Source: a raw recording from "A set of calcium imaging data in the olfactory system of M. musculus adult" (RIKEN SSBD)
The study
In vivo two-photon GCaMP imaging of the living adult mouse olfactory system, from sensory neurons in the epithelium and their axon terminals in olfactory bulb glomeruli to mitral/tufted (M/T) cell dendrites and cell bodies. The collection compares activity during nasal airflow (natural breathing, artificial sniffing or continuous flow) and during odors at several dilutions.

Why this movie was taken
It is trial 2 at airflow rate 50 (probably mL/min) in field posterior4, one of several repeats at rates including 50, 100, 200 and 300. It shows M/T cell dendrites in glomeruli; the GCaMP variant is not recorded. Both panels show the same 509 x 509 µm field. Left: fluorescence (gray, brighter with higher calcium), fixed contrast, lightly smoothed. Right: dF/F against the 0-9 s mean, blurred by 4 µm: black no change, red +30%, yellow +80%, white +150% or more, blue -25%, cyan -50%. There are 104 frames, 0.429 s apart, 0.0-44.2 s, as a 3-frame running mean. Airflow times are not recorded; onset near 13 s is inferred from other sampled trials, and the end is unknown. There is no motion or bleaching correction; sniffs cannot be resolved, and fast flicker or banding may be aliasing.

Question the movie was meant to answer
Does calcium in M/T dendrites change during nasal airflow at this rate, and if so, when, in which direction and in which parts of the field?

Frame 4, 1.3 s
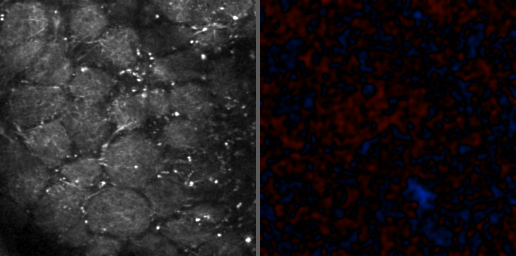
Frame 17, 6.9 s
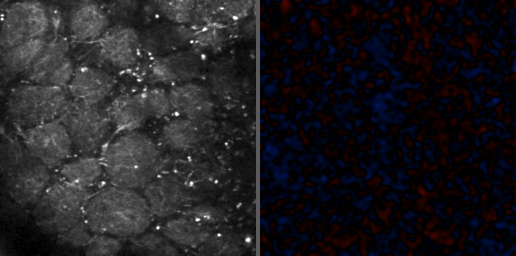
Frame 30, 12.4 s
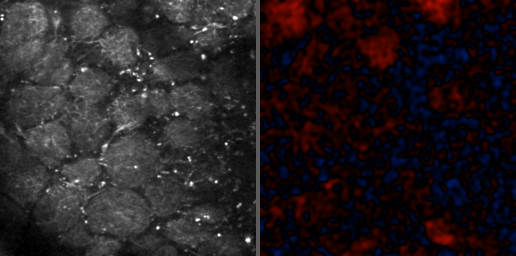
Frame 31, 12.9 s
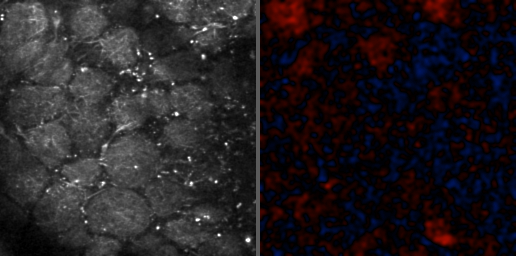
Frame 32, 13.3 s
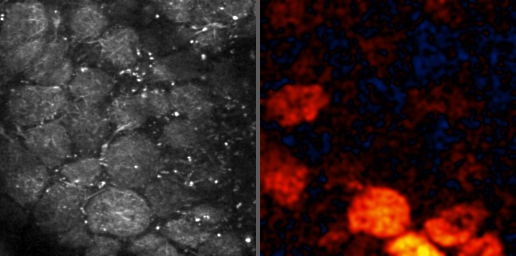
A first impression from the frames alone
One glomerulus swings spontaneously low, is briefly suppressed by flow, then stays excited to the end of the trial. Frames: the territory about 10% low at 0.9-1.3 s is at the same place as the deficit of 14-16 s and the persistent rise from about 25.7 s, which sags near 31-32 s and regrows to nearly 30% by 38-41 s. That is roughly 20 s after the probable offset. The notes report the late rise in other trials. Inference: this module may have strong tonic input that can be removed, and slow facilitation or lasting disinhibition after flow; regrowth is hard to explain by slow GCaMP clearance. The tissue is dim, so small absolute changes or axial drift are amplified in dF/F.

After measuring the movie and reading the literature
Glomerulus dims during airflow, then stays active afterwards
In all six recordings checked from one field in one mouse, a unit of the smell-processing brain dims when air starts to flow through the nose and then, from about when the flow probably stops, stays brighter than at any time before the flow for 16 to 20 seconds.

No recording without airflow and no breathing trace exist here, so whether flow causes what follows is untested.

The olfactory bulb receives smell input in round modules called glomeruli, where mitral and tufted (M/T) cells share input. The first reader saw one module low at the start, low again at flow onset, then raised to the end. That sequence is in the pixels: -8.5% at 1.3 s, -9% around 15 s, +46% at 38-41 s.

The late rise is the strong part. In 6 of 6 trials, at rates 50, 100 and 300, it exceeds every pre-flow value for an unbroken 16.3-19.7 s. The dip is weaker. It is present in 6 of 6, but in two of them (50_4 and 100_2) the glomerulus had made a drop as large before flow. The early low is of the same spontaneous kind and does not recur at a fixed time.

An artefact is unlikely. Lateral drift is at most 0.35 px, nearby puncta do not brighten, and a neighbouring glomerulus stays within 4% at rates 50-100. Smoothing and the running mean cannot make a 16 s rise. Axial drift is not formally excluded.

The timing changes the interpretation. Much of the field changes together near 24 s, so flow probably ends then, and the rise starts at 24.0-25.7 s. It therefore looks like an OFF response, not something arising 20 s after offset. It is not unique: of 21 regions, 10 are reduced during flow in at least five of six trials, and 6 of these 10 then rise. Four do not, and suppression depth does not reliably predict the late level, so a rule that suppression causes rebound is not established. Resumed breathing of room air could also supply the late drive.

OFF responses of this kind are known for odors: PMC13066794, in awake mice, reports anticorrelated ON and OFF patterns and rebound in suppressed glomeruli. What remains is an airflow case in one field of one mouse. The probable source paper could not be read, so it may already plot this.

Inside the glomerulus, a central zone becomes active 0.9-5.1 s after its surroundings in 5 of 5 trials at 50-100 and not in the single 300 trial. The order across pixels repeats (r 0.78-0.86). I tested whether this zone behaves as one cell by splitting it: the lower half lags 2.1-5.6 s and the upper half 0-1.3 s. So a single cell's tuft is not shown. Sparse labelling, no-flow trials, varied flow duration and breathing traces would decide the rest.

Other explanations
1. Return of natural or ambient sampling after flow stops drives the late rise (about 35%; compatible with the OFF description). For: a field-wide change at about 24 s. Against: the late level exceeds every pre-flow value in 6 of 6. Untestable without a breathing trace.

2. Slow activity swings independent of flow. For the dip (about 15%): core SD 2-10% before flow, and drops as large in 50_4 and 100_2. For the late rise (about 3%): against it, same onset and size above all pre-flow values in 6 of 6. A no-flow trial would settle it.

3. Axial drift or tissue settling (about 5%). For: no static label; puncta contrast falls to 0.89 in 100_2. Against: common onset in six trials, opposite signs in different glomeruli, puncta not brighter, steady adjacent glomerulus.

4. Scattered light or neuropil (about 3%). It put a +27% spike at 14 s in the uncorrected full ROI, but cannot make the core dip, and a dark-surround subtraction deepens it.

5. Blood-volume absorption (under 5%). Against: changes confined to glomerular shapes; the adjacent glomerulus is steady at rates 50-100, though it falls 9% at 300.

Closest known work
Nearest: PMC13066794 (opened, passages). M/T dendrite GCaMP6f imaging in awake mice: ON and OFF ensembles anticorrelated, OFF responses persisting for seconds or longer, rebound excitation after suppression named. Same: suppressed-then-active glomeruli, same cell class and compartment. Differs: odors, not airflow. What is left as new: the airflow case in one field, and the uneven timing inside one glomerulus, which I did not find in the passages read.

PMC4254087 (opened): rat mitral cells burst slowly and asynchronously; electrophysiology, bursts usually over 100 s.
PMC3027679 (opened): deodorised nasal airflow and its rate change rat M/T activity; no OFF rebound in the passages read.
PMC13116878 (opened): basal glomerular activity in awake mice depends partly on airflow.
PMC8059884 (opened): suppressive M/T calcium signals nearly always accompany reduced glutamate.
PMC5890244 (opened): sister M/T cells respond diversely to most ligands of one receptor.
PMC11908152 (opened): M/T glomeruli with non-monotonic dependence on odor concentration.
Patterson 2013 (odor afterimage, PMC3761593) was not in the open collection. My search for sister-tuft imaging was refused because searches had run out, so novelty of the sub-glomerular timing was not searched.

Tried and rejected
- One-cell reading of the Y-shaped territory: upper and lower halves disagree.
- Dip as a clear flow effect in every trial: not larger than pre-flow swings in 2 of 6.
- Deeper suppression gives larger rebound: not a general rule.
- Graded effect of rate: -1 to -15% at 50, -27% at 100, -21% at 300 at 18-23 s; one trial each at 100 and 300, and 100_2 was falling before flow.
- Full late-rise ROI: contaminated by the bright left neighbour; replaced by a core ellipse.
- Map correlation as evidence for a special territory: other seeds also give median r 0.24-0.72.
- The 31 s sag: specific to this trial.
- Display processing as the cause: the gray panel is 8-bit, gamma-coded, lightly smoothed and a 3-frame running mean. I linearised it and did not use the colored dF/F panel. Averaging blurs timing by about 1.3 s, so lags under about 1 s are not secure; it cannot create a rise of 16 s. The unsubtracted detector offset affects percentages, not signs or order. It is a single optical plane, so overlap in depth cannot be ruled out.

